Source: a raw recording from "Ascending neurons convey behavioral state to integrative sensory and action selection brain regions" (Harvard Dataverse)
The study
A screen of ascending neurons, which project from the ventral nerve cord to the brain, in adult female Drosophila. Axons were imaged in the neck connective while tethered flies behaved on a spherical treadmill, spontaneously or after CO2 puffs.

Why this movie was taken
To represent one line of the screen; different lines label different neurons and are not each other's controls. SS52147 split-Gal4 drives OpGCaMP6f (cyan, calcium) and tdTomato (red, activity-independent). Top: side camera, fly facing right, scale unknown. Bottom: simultaneous two-photon cross-section, about 0.14 µm/pixel horizontally, vertical scale unknown. White outlines and magenta numbers 0 and 1 are burned-in axon ROI marks. The excerpt is 300 frames at 30 frames/s (0 to 9.97 s); the two-photon image updates only about 4.3 times/s. A CO2 puff comes from a needle in front of the fly at 3.8-4.2 s (±0.2 s). This is a compressed, shrunken, automatically chosen part of a longer video. Speckle is noise and can mask small changes; black margins are probably padding or motion correction; the fastest leg steps are barely resolved.

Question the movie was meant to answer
What does the fly do during the recording, and does the calcium signal in the marked axons vary with its behavior or the puff?

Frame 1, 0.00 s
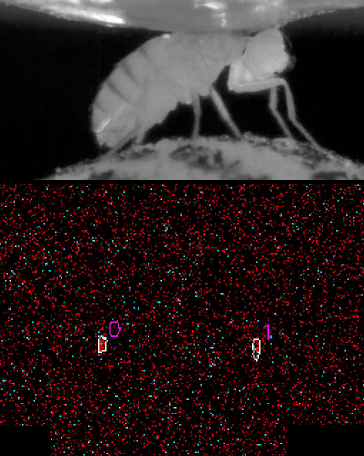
Ascending neurons have their cell bodies in the ventral nerve cord, where leg and body circuits run, and send axons through the neck to the brain, telling it what the body is doing. Here a tethered female stands on a ball she can turn with her legs, while two-photon imaging cuts across her neck connective. SS52147 labels one axon on each side of this section, probably a left-right pair. When such an axon fires, calcium enters through voltage-gated channels and OpGCaMP6f brightens; tdTomato ignores calcium, so it marks where the axon lies and helps separate activity from tissue movement. The recording asks whether calcium rises with walking, grooming, resting or the coming CO2 puff, an odour that flies often avoid.

At this moment the fly appears to be standing: the visible legs rest on the ball, sharply outlined and bearing load, with the forelegs reaching ahead, although one frame cannot rule out slow movement. Axon 0 holds a small cluster of tdTomato and axon 1 only a trace, while OpGCaMP6f in both is no stronger than the surrounding speckle. That fits low calcium in both axons, but photon noise this heavy could hide modest activity, so this is only a provisional baseline.

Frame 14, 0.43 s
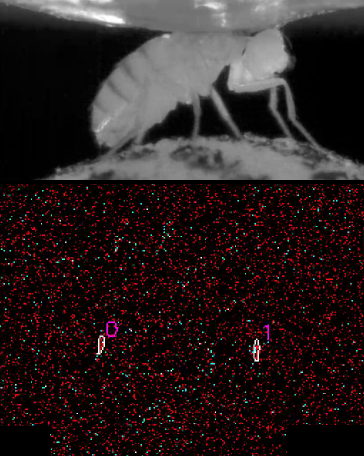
The fly is standing still: over 0.43 s her legs keep their joint angles and footholds, and the ball's surface pattern stays in place beneath them, which settles the doubt left by the first frame. Standing still is not neural silence, because leg motor neurons probably keep firing to hold her posture while load and joint sensors report to the nerve cord. What has stopped is the rhythmic leg movement of walking or grooming.

Neither ascending axon shows a lasting calcium rise during this rest. Axon 0 keeps its tdTomato with almost no OpGCaMP6f. Axon 1 holds a few OpGCaMP6f pixels, more than most equal areas of the section, as low resting calcium or a brief small rise would give, but they are too few to tell these from chance. Axon 1 also shows slightly more tdTomato, which cannot mean activity and is probably photon noise or a small shift of the tissue. With only about two new two-photon images, quiet axons are consistent with rest, but weak firing remains possible.

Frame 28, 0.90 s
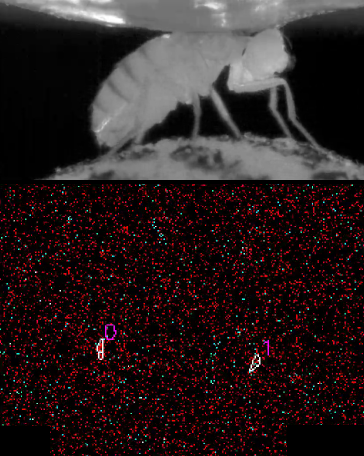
The fly keeps standing without a step or a grooming stroke. Her visible legs hold the same joint angles and footholds, and the ball stays put beneath them, so rest has now lasted about 0.9 s. Both ascending axons still look quiet: of two further two-photon updates, only the second leaves a few OpGCaMP6f pixels in axon 0, which keeps some tdTomato, and neither raises axon 1. This fits the low-calcium baseline for rest, but does not yet show that these neurons follow behavior, because there is no movement to compare with.

The outlined position of axon 1 drops more than that of axon 0 although the body outside is still. The nerve cord may be shifting or deforming slightly inside the neck, perhaps through gut or hemolymph movements that the side camera cannot see, but with so few photons the outlining itself may also wander. Axon 1's tdTomato, a little stronger earlier, is weak again, which supports noise or tissue shift over any biological change.

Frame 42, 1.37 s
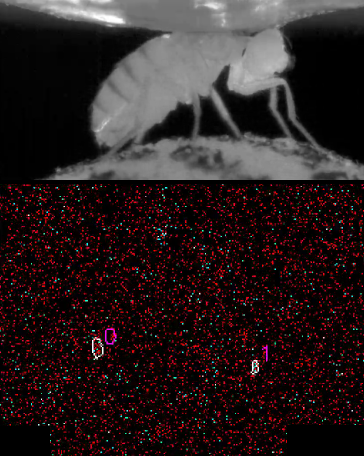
The fly is still resting, now for about 1.4 s: her legs keep the same joint angles and footholds and the ball does not turn, so her leg muscles are probably just holding posture. The ascending axons stay at a low level too. The first of two new two-photon updates adds no OpGCaMP6f, while the second puts a small scatter in both axons, clearest in axon 1, slightly more than the surrounding speckle. Seen in one update during complete rest, this is probably resting indicator brightness plus photon noise, though a weak brief calcium rise is possible. Axon 0 keeps its sparse tdTomato.

The outline of axon 1 drops further and then partly rises again while axon 0 hardly moves. This back-and-forth, with no body movement, makes a steady displacement of the nerve cord less likely; small local tissue movement or uncertain outlining of a dim axon would explain it better.

A faint group of OpGCaMP6f-channel pixels, well away from both axons and roughly midway between them, recurs in about the same place across these updates, so it is probably not pure noise. It could be a weakly labelled unmarked process or autofluorescent tissue; without matching tdTomato, I cannot call it neuronal activity.

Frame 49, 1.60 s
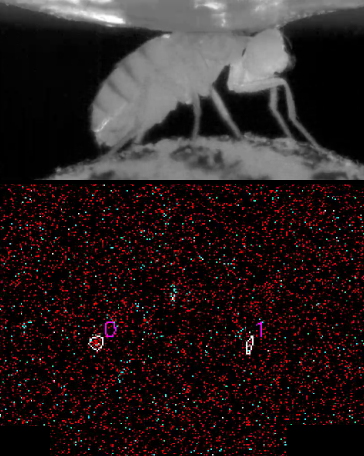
The fly goes on resting, now for 1.6 s, with the same leg posture and footholds on an unmoving ball, and neither ascending axon shows a calcium response. The single new two-photon update, at the end of the interval, gathers axon 0's tdTomato into a more compact cluster without any matching OpGCaMP6f. As tdTomato ignores calcium, this probably means the axon lies better in the imaging plane or that a few more photons were caught. Axon 1 is still barely labelled, and its outline has risen almost level with axon 0, again without visible body movement.

The OpGCaMP6f group between the axons now appears much closer to their level, moving opposite to both outlines, so a rigid shift of the nerve cord cannot explain it. That weakens my earlier suggestion of one fixed structure: this may be a different patch, local tissue deformation or chance clustering. A few pixels now carry both signals, but too few to identify a neuron.

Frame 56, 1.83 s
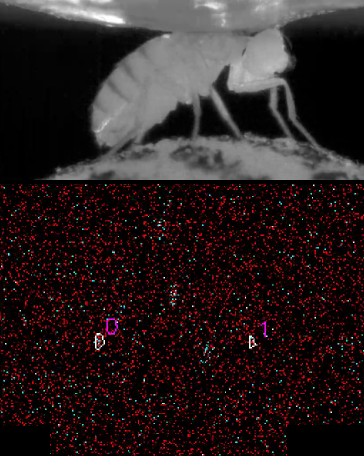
The fly keeps resting, now for about 1.8 s, with every visible leg holding its joint angles and foothold on a still ball. Neither ascending axon shows a clear calcium response: the one new two-photon update puts a few OpGCaMP6f pixels inside axon 0, slightly more than the speckle around it. This small excess probably reflects low resting OpGCaMP6f and photon noise. The compact tdTomato cluster in axon 0 has already thinned out, so it was probably a chance gain in photons or a brief change of focus.

The patch between the axons stays where it was in the previous update and again carries some tdTomato along with OpGCaMP6f. A real structure there, perhaps a weakly labelled process or autofluorescent tissue, now looks more likely than chance clustering. A second, looser OpGCaMP6f group appears between that patch and axon 1, but without a clear tdTomato partner and in a single update it cannot be called a firing axon.

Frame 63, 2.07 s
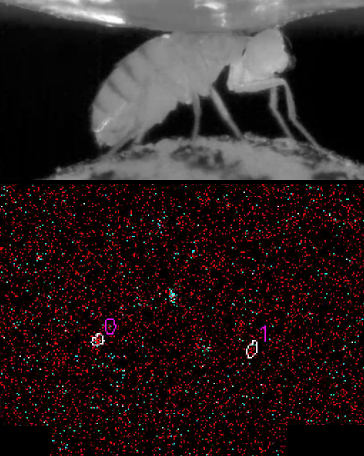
The fly keeps resting, now for about 2.1 s, without shifting a leg or turning the ball, and neither ascending axon shows a calcium response. The one new two-photon update, at the end of the interval, finds tdTomato inside both axons but no OpGCaMP6f above the surrounding speckle. Axon 1's outline is larger and lower again while axon 0's barely moves, which fits unsteady outlining of a dim axon or slight local tissue movement.

The patch between the axons holds its place for a third update, so a real structure there is now more likely. It is tighter and richer in OpGCaMP6f-channel signal, with less tdTomato. A calcium rise in a weakly labelled process could do this, but so could chance photon counts or autofluorescence. The looser group nearer axon 1 recurs in about the same place, though fainter, so it may not be pure noise either; its identity remains unknown.

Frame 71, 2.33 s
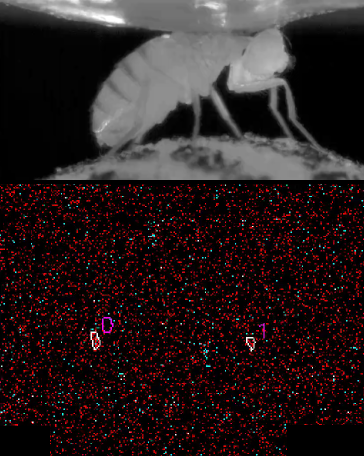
The fly keeps resting, now for about 2.3 s, with unchanged leg posture on a still ball, and neither ascending axon shows a calcium response. The one new two-photon update leaves tdTomato in both axons, sparser in axon 1, without OpGCaMP6f above the speckle. Axon 0's outline lengthens and axon 1's shrinks, again more like uncertain outlining than biology.

The compact patch between the axons has disappeared within this single update. I was therefore too ready to treat it as a fixed structure. A calcium fall could dim OpGCaMP6f, although such complete loss in about 0.2 s would be fast, and it could not remove the tdTomato seen there earlier. Something slipping out of the imaging plane, perhaps a process or an autofluorescent body, is a better guess; chance clustering also remains possible. The looser group nearer axon 1 persists for a third update, so it may be a dim real structure, but it has no clear tdTomato partner and its identity stays open.

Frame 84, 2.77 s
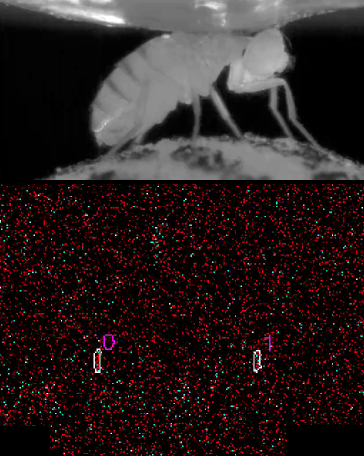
The fly goes on resting, now for about 2.8 s, holding her leg posture on a still ball, but the tissue inside her neck probably moves. Both axons drop together and look stretched along the same direction in the last of two new two-photon updates. Uncertain outlining of one dim axon would not easily do that; nerve cord movement during the slow scan would, perhaps driven by gut or hemolymph, although motion correction could add to it. My earlier preference for outlining error therefore fits this shift less well.

Axon 0 holds a few OpGCaMP6f pixels in both updates, at its upper edge in the first, and axon 1 gains a similar scatter in the second. These are slightly above the speckle but within the small excursions seen earlier in her rest, so they are more likely resting indicator brightness than a response. The loose group nearer axon 1 survives one more update, then scatters as the tissue shifts, while more OpGCaMP6f-channel pixels appear diffusely below the axons. Tissue entering the imaging plane would explain this better than firing.

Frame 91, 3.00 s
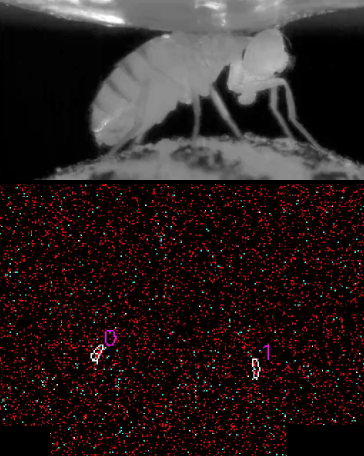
The fly breaks her rest by starting to extend her proboscis: over about 0.2 s the mouthparts swing down and out from beneath her head, while her legs keep their footholds on a still ball. In flies generally, motor neurons in the brain's subesophageal zone drive the muscles that unfold the proboscis, so this can happen without leg movement. The puff has not yet come and no food is visible, so the extension is probably spontaneous.

Neither ascending axon shows a clear calcium response in the one new two-photon update: axon 0 keeps its tdTomato with a few OpGCaMP6f pixels, no more than in the update before the mouthparts moved, and axon 1 shows no convincing excess. One update is too little to exclude a response, especially a delayed one. Axon 0 tilts and rises while axon 1 drops slightly, so the tissue probably deforms as the head muscles pull. The shift I linked to gut or hemolymph may instead have been the beginning of this movement.

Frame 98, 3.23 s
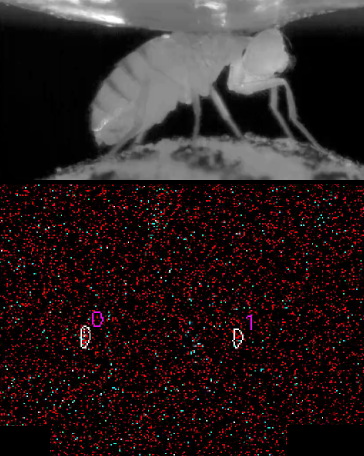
The fly cancels her proboscis extension almost as soon as she makes it: the mouthparts stay lowered until about 3.13 s, then fold back beneath her head by about 3.2 s. What I called the start of an extension was therefore a brief, partial one, completed without any leg step or ball movement. In flies generally, separate muscles extend and retract the proboscis, so brain motor neurons probably switched from one set to the other.

The single new two-photon update arrives as retraction ends, and both axons have moved sideways and upward together, by about 2 µm horizontally. This supports real displacement of the nerve cord by head muscles or hemolymph pressure. Neither ascending axon clearly brightens in OpGCaMP6f, although both keep some tdTomato, so this movement has no evident calcium response yet; a delayed one remains possible. An OpGCaMP6f-channel patch reappears between the axons, as expected if the tissue slips back into the imaging plane, but its identity remains unknown.

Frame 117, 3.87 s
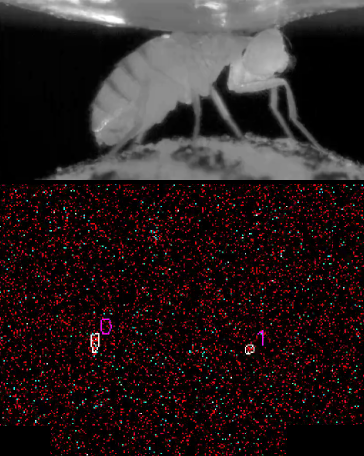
The fly has returned to rest: her mouthparts stay folded and her legs hold their footholds on a still ball. Her neck tissue takes longer to settle. Over two new two-photon updates, both axons slide sideways by about 1.5 µm and move lower, reversing much of the sideways shift and part of the upward one. They keep nearly the same spacing, so the nerve cord is probably relaxing as a unit after the proboscis retracted, perhaps as muscle tension or hemolymph pressure evens out.

Neither ascending axon brightens in OpGCaMP6f clearly above the speckle, although tdTomato remains in both and is compact in axon 1. A delayed calcium response to the brief extension is now less likely, though a weak one could still hide in the noise. The patch between the axons thins to a few pixels, as expected if it left the imaging plane.

The CO2 puff may just be starting, but the fly shows no reaction, and the latest two-photon update is probably too early to test the axons' response.

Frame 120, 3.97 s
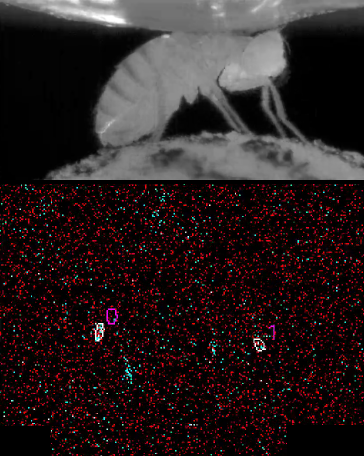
The fly abruptly lurches backward as one of her ascending axons brightens. Her legs leave their resting posture by 3.90 s, swing or replant by 3.93 s, and stand in new places by 3.97 s, while the ball's surface beneath her moves toward her head, the direction of brief backward walking in tethered flies (PMC6197219). Air blown from the front would not readily turn the ball that way. The puff is due about now, so this is probably an avoidance or startle response, although its uncertain timing and one trial leave a spontaneous start possible. Wind alone could also trigger it.

In the single new two-photon update, axon 0 holds about three times its average OpGCaMP6f during rest without any gain in tdTomato, and axon 1 a smaller excess. Better focus should raise both labels, so calcium has probably risen, at least in axon 0. The slow scan cannot say whether this began before or after the legs moved. Both axons also shift, unequally, and an unmarked OpGCaMP6f-channel streak near axon 0 brightens strongly, with a weaker patch near axon 1. These may be firing processes too, or tissue entering the imaging plane.

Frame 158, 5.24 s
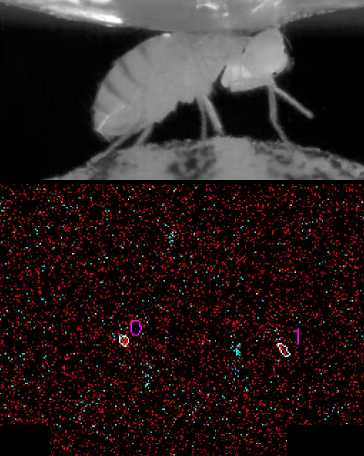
Axon 0's calcium rise outlasts the fly's backward lurch, which is over by 4.0 s, when the ball already turns toward her abdomen. Through 4.87 s axon 0 carries on average more than twice its resting OpGCaMP6f while its tdTomato does not increase; by 5.1 s the signal is falling. Axon 1 brightens more briefly, peaking around 4.17 s, and is back near rest by 4.4-4.9 s. Coming with the puff and the lurch, this suggests that the neurons report a startle, the air stimulus or the sudden leg movement.

Meanwhile the ball is almost still from 4.1 to 4.6 s, then the fly walks forward in short bouts at 4.6-4.75 s and 5.0-5.17 s. She extends her hind legs behind her by 4.8 s. A foreleg swings at about 4.63, 5.05 and 5.24 s, with both forelegs planted between the last two, so these are separate steps. Axon 0 fades while she is still stepping, so forward walking alone does not sustain its signal.

The unmarked OpGCaMP6f-channel patches near axon 1 and below axon 0 brighten to about four times their resting level, then fade. The background rises far less. Shared activity or tissue entering focus could explain this.

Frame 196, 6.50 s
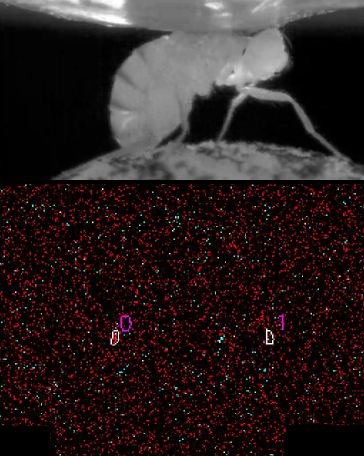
The fly pauses, resumes walking, then curls her abdomen down to the ball. Between 5.24 and 5.44 s the ball barely turns while she plants the raised foreleg, ending that step. From about 5.5 s the ball moves toward her abdomen again and her middle legs alternate, as in forward walking. By about 6.27 s she has planted one foreleg far ahead while her middle legs trail backward, and by 6.50 s her abdomen bends sharply downward as the ball slips slightly the other way. Ventral abdominal muscles have probably contracted, perhaps to brace or push against the ball; abdomen bending also accompanies egg-laying, but no egg is visible.

Axon 0's calcium response has ended: its OpGCaMP6f is back at the resting level by 5.3 s, apart from a scatter at 5.57 s, and neither ascending axon brightens again during the walking or curling, although axon 0 keeps clear tdTomato. Both axons move about 5 µm sideways by 6.07 s, then return most of the way, and the unmarked patches largely follow, so the neck tissue is moving. Those patches dim by 6.50 s, perhaps from lost focus. The latest update may be too early to exclude a response to the curl.

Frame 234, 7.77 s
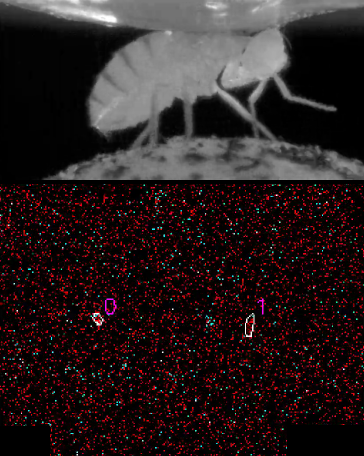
The fly uncurls her abdomen and then lowers it again, so the curl was not a single sustained act. The abdomen lifts clear of the ball by 6.70 s, just as the ball turns briefly toward her head, and is straightest around 6.9 s. It comes back down close to the ball from 7.14 to 7.57 s while she walks forward, then rises by 7.77 s. Ventral and dorsal abdominal muscles probably trade dominance. Her legs keep being replanted, with a foreleg swinging at about 6.67 and 7.77 s, so she is stepping as well. Repeated bending during stepping suits postural adjustment or pushing better than egg-laying, and still no egg appears.

Both axons sit higher at 6.73 and 7.67 s, as the abdomen rises, but lowest at 6.97 s, when it is still lifted. Body movement therefore probably pulls on the neck tissue, but abdomen height alone does not explain the shift. Axon 0 gains a few OpGCaMP6f pixels at 6.73 s, within its range at rest, and axon 1 shows no convincing change, so neither the curl nor the brief backward turn brings a response like the one at the puff. The unmarked patches return only faintly as the tissue moves.

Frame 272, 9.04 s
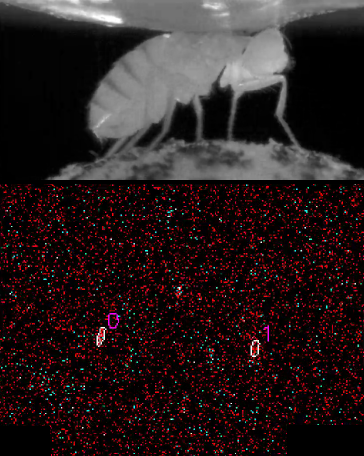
The fly makes one more quick forward bout, then stops walking and returns to rest. The ball turns steadily toward her abdomen from about 7.87 to 8.2 s and has almost stopped by 8.23 s. A foreleg swings at about 7.77, 7.9 and 8.2 s, with both forelegs planted in between, and the last swing ends with the foreleg planted by 8.27 s. The body settles until about 8.4 s, and every visible leg then keeps its foothold through 9.04 s. Bringing that foreleg down as the ball slowed suggests a final placement into a stable stance. Leg circuits have probably switched from rhythmic stepping to holding posture, while the abdomen stays lowered without further bending.

Axon 0 holds a few more OpGCaMP6f pixels during this bout, well short of its response at the puff, and falls to speckle level once she rests; axon 1 shows no lasting change. That could be weak activity during fast stepping, but it is too close to the resting range to be sure. Both axons shift about 2.5 µm sideways by 7.97 s, partly return, then stay within about 1 µm, supporting body movement as the main cause of neck displacement. The unmarked patches still vary during rest, so leg movement does not explain all their changes.

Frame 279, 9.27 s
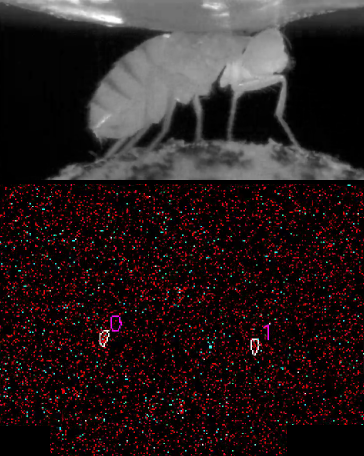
The fly keeps resting, now for almost 0.9 s since her body settled. Every visible leg holds its foothold on a still ball, and her abdomen stays lowered without bending, so her muscles are probably only holding posture again.

Neither ascending axon shows a calcium response in the one new two-photon update: both keep some tdTomato, without OpGCaMP6f above the surrounding speckle. If anything, axon 0 is fainter in OpGCaMP6f than it was on average during the rest before the puff, so there is no sign of a late rise about 5 s after it, though weak activity could still be hidden.

Axon 0 moves roughly half a micrometre toward axon 1 and slightly down, while axon 1 rises slightly. Such small, unequal changes in a still fly fit minor tissue deformation or uncertain outlining. The unmarked patch nearest axon 1 becomes more compact in the OpGCaMP6f channel, while the one midway between the axons but above them loosens. Opposite changes during rest suggest slight refocusing or photon noise rather than a shared calcium response.

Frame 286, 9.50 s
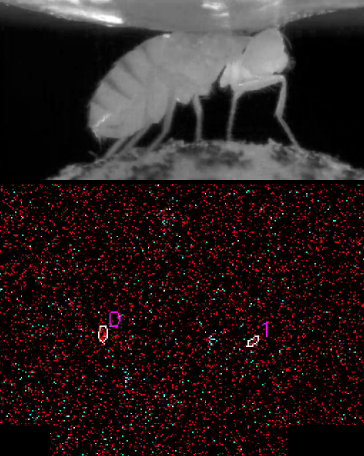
The fly keeps resting, now for about 1.1 s, with the same footholds, a still ball and an unmoving abdomen, so her leg circuits are probably still just holding posture. Neither ascending axon shows a calcium response in the one new two-photon update: axon 0 keeps clear tdTomato and axon 1 a sparser trace, without OpGCaMP6f above the surrounding speckle. More than 5 s after the puff, a late response looks still less likely, though weak activity could be hidden.

Both axons now rise slightly together, and the unmarked patch nearest axon 1 rises with them. This shared shift, unlike the unequal one before, fits a small movement of the nerve cord better than uncertain outlining, perhaps driven by gut or hemolymph. That patch loosens again just after becoming compact, while the one above and midway between the axons is no longer distinct. A loose OpGCaMP6f-channel group appears below axon 0, but a single update cannot separate tissue entering focus from chance clustering.

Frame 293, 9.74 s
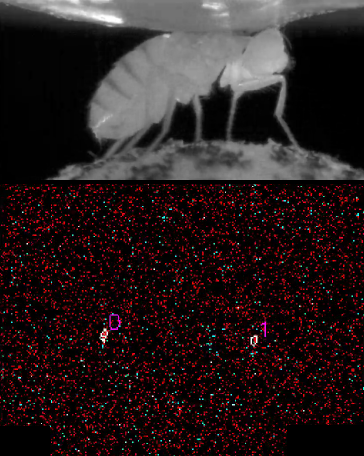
The fly keeps resting, now for about 1.3 s, with every foothold, the ball and her lowered abdomen unchanged, so her leg muscles are probably still just holding posture. Neither ascending axon shows a calcium response in the one new two-photon update. Axon 0 keeps compact tdTomato, with a few OpGCaMP6f pixels just outside its upper and lower ends, too few to separate from speckle; axon 1 shows only a trace of tdTomato. So both axons stay as quiet as in the rest before the puff, or slightly quieter, although weak activity could be hidden.

The small shared rise of the axons does not continue: both stay within about half a micrometre, so the neck tissue is nearly as still as the body. Even so, the unmarked patch nearest axon 1 spreads into a looser group, which favours photon noise or slight refocusing over sideways movement. The loose group below axon 0 recurs, so it may be real tissue, but its identity remains unknown.

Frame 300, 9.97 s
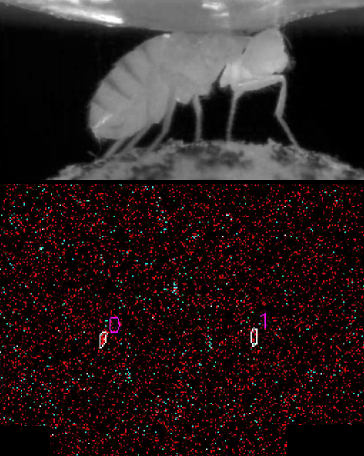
The fly is still resting when the excerpt ends, about 1.6 s after her body settled, with her footholds, the ball and her lowered abdomen unchanged. Neither ascending axon shows a calcium response in the one new two-photon update: axon 0 keeps compact tdTomato, and axon 1 has only a trace, with a pixel or two of OpGCaMP6f at its lower end. Axon 0 drops slightly while axon 1's outline lengthens upward, again fitting uncertain outlining or slight deformation.

The unmarked patch above and between the axons returns, the one nearest axon 1 narrows, and the group below axon 0 persists for a third update. Recurrence supports real tissue, but refocusing, noise and calcium changes remain possible.

Axon 0 therefore ends quiet after a single clear rise, the one lasting about a second from the puff and backward lurch, which axon 1 shared more weakly and briefly. Rest, proboscis extension, forward walking and abdomen bending brought nothing comparable. These neurons probably respond to something about the puff or the startle, but one noisy trial cannot separate the two.

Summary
Ascending neurons carry signals about the body from the ventral nerve cord to the brain. In SS52147, OpGCaMP6f should brighten when calcium enters a firing axon, while tdTomato marks the axon regardless of activity. The fly rests until about 2.8 s, partly extends her proboscis and folds it back by 3.2 s, then rests again. At 3.90-3.97 s, near the expected puff, she lurches backward for about 0.1 s, probably in avoidance or startle. With it, axon 0 brightens in OpGCaMP6f to more than twice its resting level for about a second, without a tdTomato gain; axon 1 brightens more weakly and briefly. The ball reverses by 4.0 s, is almost still until 4.6 s, and she then walks forward in short bouts, pausing around 5.3 s. From about 6.1 to 7.8 s she keeps stepping while lowering, lifting and again lowering her abdomen. After a last quick bout she plants a foreleg by 8.27 s and rests from about 8.4 s to 9.97 s, with axon 0 slightly dimmer than before the puff. The neck tissue shifts with several of her movements.

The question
The movie answers partly. Her behavior is clear: rest (0.00 and 1.83 s), a brief proboscis extension (3.00 s; retracted by 3.23 s), a backward lurch (3.97 s), forward walking in bouts (4.6-5.24 s), stepping with abdomen bending (6.50-7.77 s) and rest (9.97 s). Axon 0's calcium signal probably does vary: it rises with the puff and lurch (3.93-4.87 s) and is back at its resting level by about 5.3 s. Axon 1's excess (3.93-4.17 s) is less certain. Proboscis extension, later forward walking and abdomen bending bring no comparable rise, although axon 0 has a few extra pixels in the quick bout at 7.9-8.13 s. Sparse photons and slow two-photon updates could hide weak or brief responses, and tissue movement may add to the signal. With one trial and uncertain puff timing, I cannot tell CO2 from wind, nor a sensory response from one to the lurch.

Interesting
First, axon 0's calcium rise comes with the startle and fades while she is still stepping, so it may report the air stimulus or a sudden leg movement rather than walking itself. I am fairly sure of the rise, much less of its cause. Repeated CO2 and air puffs, with the legs free or immobilised and spontaneous backward steps for comparison, would separate these.

Second, the neck tissue moves when the mouthparts or legs and abdomen move, and seems slow to settle after the proboscis retracts (3.23-3.87 s). Head muscles or hemolymph pressure may pull on the nerve cord. I am fairly sure of the displacement, much less of its cause. Faster volumetric tdTomato imaging during triggered proboscis extension, with and without neck or head muscle paralysis, could test it.

Third, an unmarked OpGCaMP6f-channel patch recurs roughly 6 µm from axon 1, on the side toward axon 0 (1.83, 3.23, 7.77 and 9.97 s), and it and another below axon 0 brighten about fourfold around the puff (4.17-4.4 s). They may be weakly labelled processes that fire with axon 0, or autofluorescent tissue moving into focus. I am moderately sure that they are real tissue, not that they are neuronal. Flies lacking OpGCaMP6f and antibody-stained neck sections could identify them.

